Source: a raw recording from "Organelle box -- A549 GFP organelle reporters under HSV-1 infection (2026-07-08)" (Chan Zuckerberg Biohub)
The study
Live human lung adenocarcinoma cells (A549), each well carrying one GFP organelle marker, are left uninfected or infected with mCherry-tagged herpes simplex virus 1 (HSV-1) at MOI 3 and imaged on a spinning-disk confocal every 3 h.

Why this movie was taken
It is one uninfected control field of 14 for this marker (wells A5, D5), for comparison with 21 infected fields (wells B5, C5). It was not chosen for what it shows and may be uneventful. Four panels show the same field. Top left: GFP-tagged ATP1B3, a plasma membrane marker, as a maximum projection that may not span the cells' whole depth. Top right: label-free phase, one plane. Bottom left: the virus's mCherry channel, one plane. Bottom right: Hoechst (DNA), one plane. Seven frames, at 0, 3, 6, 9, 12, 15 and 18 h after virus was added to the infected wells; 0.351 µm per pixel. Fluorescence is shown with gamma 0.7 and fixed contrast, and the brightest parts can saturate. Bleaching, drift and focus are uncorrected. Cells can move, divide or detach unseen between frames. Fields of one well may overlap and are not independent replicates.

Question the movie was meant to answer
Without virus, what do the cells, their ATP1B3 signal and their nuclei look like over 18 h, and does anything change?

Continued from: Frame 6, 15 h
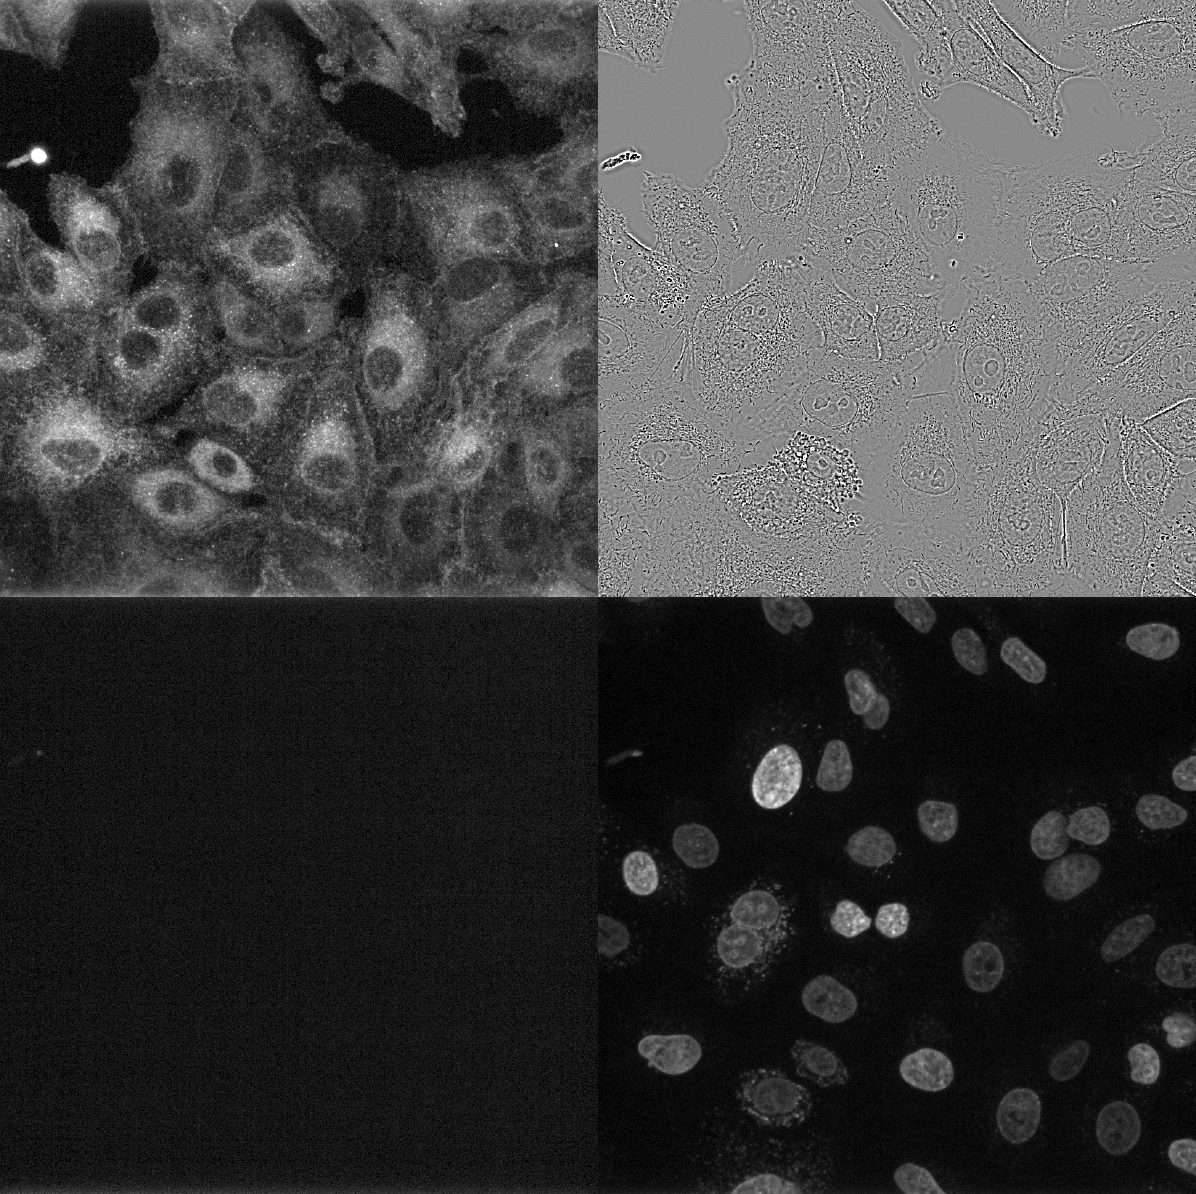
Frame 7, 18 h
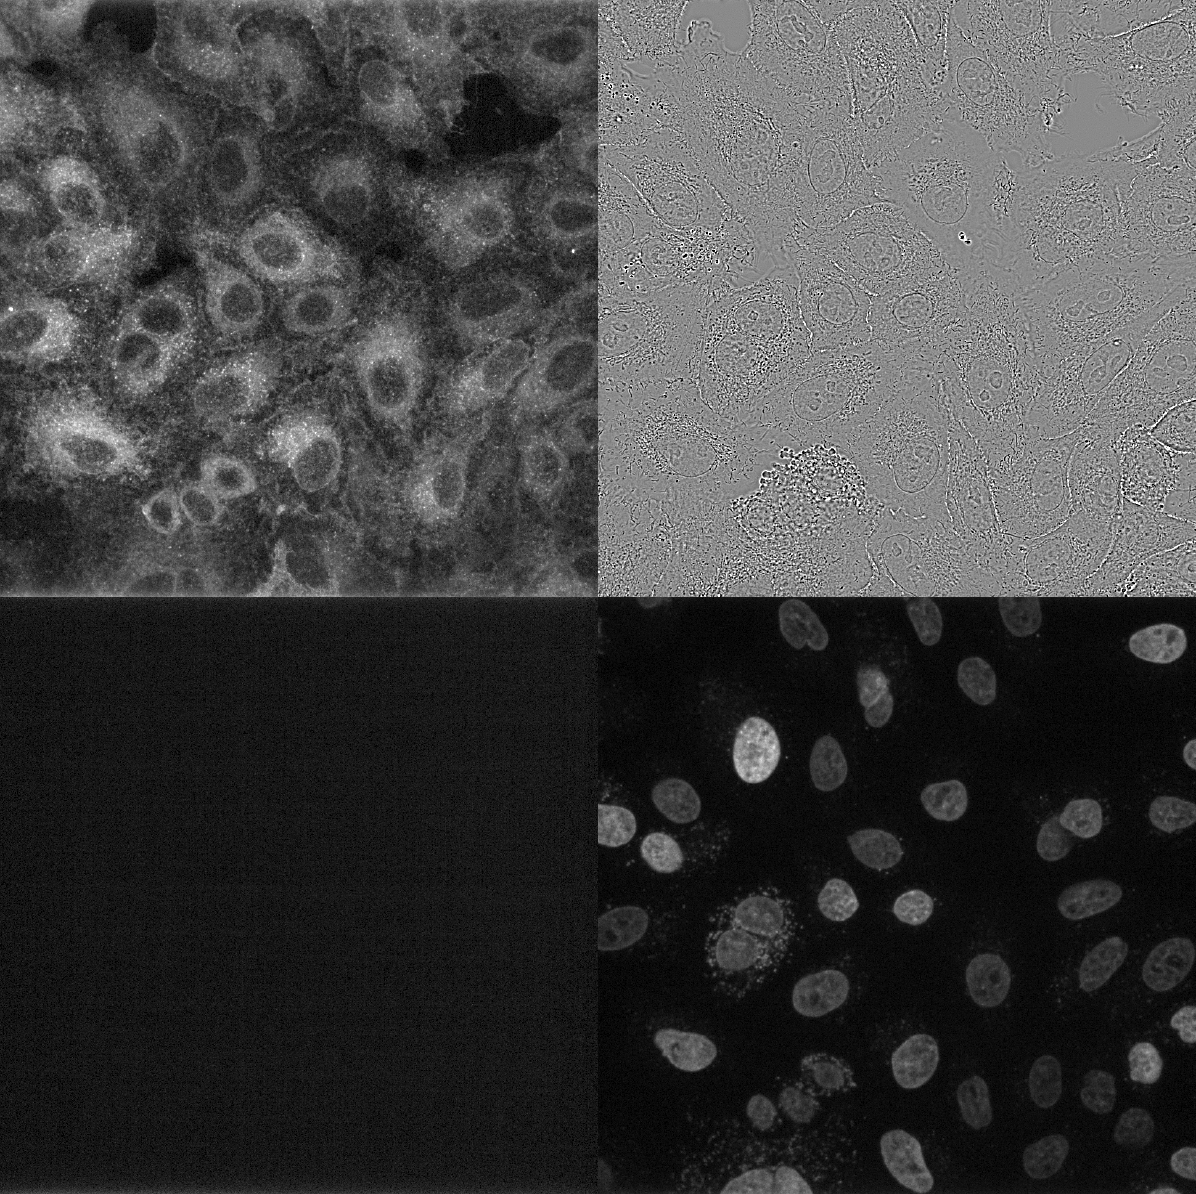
The uninfected cells are still dividing and closing the sheet. The larger vesicle-rich cell's nucleus, ringed by Hoechst specks at 15 h, has given way to two smaller nuclei, each in a compact cell outlined by ATP1B3 beside its unchanged neighbour. Mitosis fits best, so the persistent vesicles and dye specks probably did not stop it cycling. At lower right, two large, dim nuclei have become four smaller ones. Each likely pair together carries about the mother's Hoechst signal, so two further divisions are probable.

The daughters near the centre have separated from about 15 to 27 µm, with rounder nuclei and smoother chromatin, as expected for cells respreading and decondensing in G1.

Spreading was strong: cells now cover about 95% of the field, neighbours covered most of the upper-left space, and the thick-edged spindle cells at the top flattened. The dead fragment is gone, either washed away or engulfed, leaving the viral channel blank. Binucleate and overlapping bridged nuclei persist. ATP1B3 stays perinuclear, punctate and marginal, so over 18 h this control changed mainly through migration and proliferation.

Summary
Without virus, these A549 cells behaved as a proliferating, motile epithelial cancer line that turned a sparse layer into a nearly closed sheet, covering about half the field at 0 h and 95% at 18 h. ATP1B3, the Na⁺/K⁺-ATPase β3 subunit, belongs to a pump whose subunits leave the ER only once assembled (PMC8192048). Here it marked cell surfaces, margins and contacts, with puncta and a perinuclear pool. From 0 to 6 h, retracted and blebby cells spread broad margins and enclosed gaps. By 9 h, two nuclei at the right had probably become four, and a nearby cell, pinched into two lobes, held two condensed DNA masses. Their decondensation by 12 h favours telophase over apoptosis. Further daughter pairs appeared at 12, 15 and 18 h, and the 15 h pair moved apart from 15 to 27 µm with smoothing chromatin. Visible nuclei rose from roughly 27 to 44, edge-cut ones included, through division and probably some immigration. By 18 h, substantial open space remained only near the top. Indented nuclei could be lost at division, whereas the binucleate and overlapping pairs persisted.

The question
Partly answered. Uninfected cells spread, migrate and divide; their nuclei stay mostly oval with interphase chromatin, and the viral channel shows only a dead fragment, gone by 18 h. Compare 0, 9 and 18 h. Odd nuclear shapes, Hoechst specks and crowded vesicles therefore occur without virus. ATP1B3 keeps its basic distribution, but it is not constant: its typical level in cells falls by about a fifth by 9–12 h and recovers slightly, and bright puncta thin out early. Two other control fields show a similar early fall in level and in bright puncta. In one infected field checked alongside, viral mCherry instead fills many cells by 18 h while ATP1B3 dims strongly and gathers in bright clumps. Projection depth, bleaching and focus prevent me from calling the control drift a change in amount or trafficking, and one field with 3 h gaps cannot give division rates or typical variation.

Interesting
1. ATP1B3 becomes concentrated around nuclei only transiently: its perinuclear-to-outer ratio rises from about 1.1 at 0 h to 1.45 at 6 h and falls to 1.25 by 18 h, so it does not simply follow crowding. Bright puncta per cell area fall about threefold by 9 h. A second sparse control field shows the same rise and partial fall, a denser one hardly any. Spreading that thins cell margins, or recovery from handling with altered endocytosis, could explain it. I am fairly confident of the pattern, not its cause. Surface labelling, full z-stacks and endosome markers would separate these.

2. Hoechst specks accumulate without virus: their share of perinuclear cytoplasm rises about 2.5-fold here and threefold or more in two other control fields. The larger vesicle-rich cell nevertheless apparently divides between 15 and 18 h. Dye-loaded lysosomes or mitochondrial DNA are candidates, and either may be compatible with cycling; confidence is moderate. Lysosome, lipid and mitochondrial dyes with 10-minute imaging, plus a Hoechst-free control, would test this.

3. The binucleate cell and the overlapping nuclei, joined by a DNA strand at 0 h, show no division over 18 h. Cell-cycle delay after faulty mitosis is possible, but 18 h may be less than one cycle, so confidence is low. Longer tracking with a FUCCI reporter, then p21 and lamin staining, would test it.

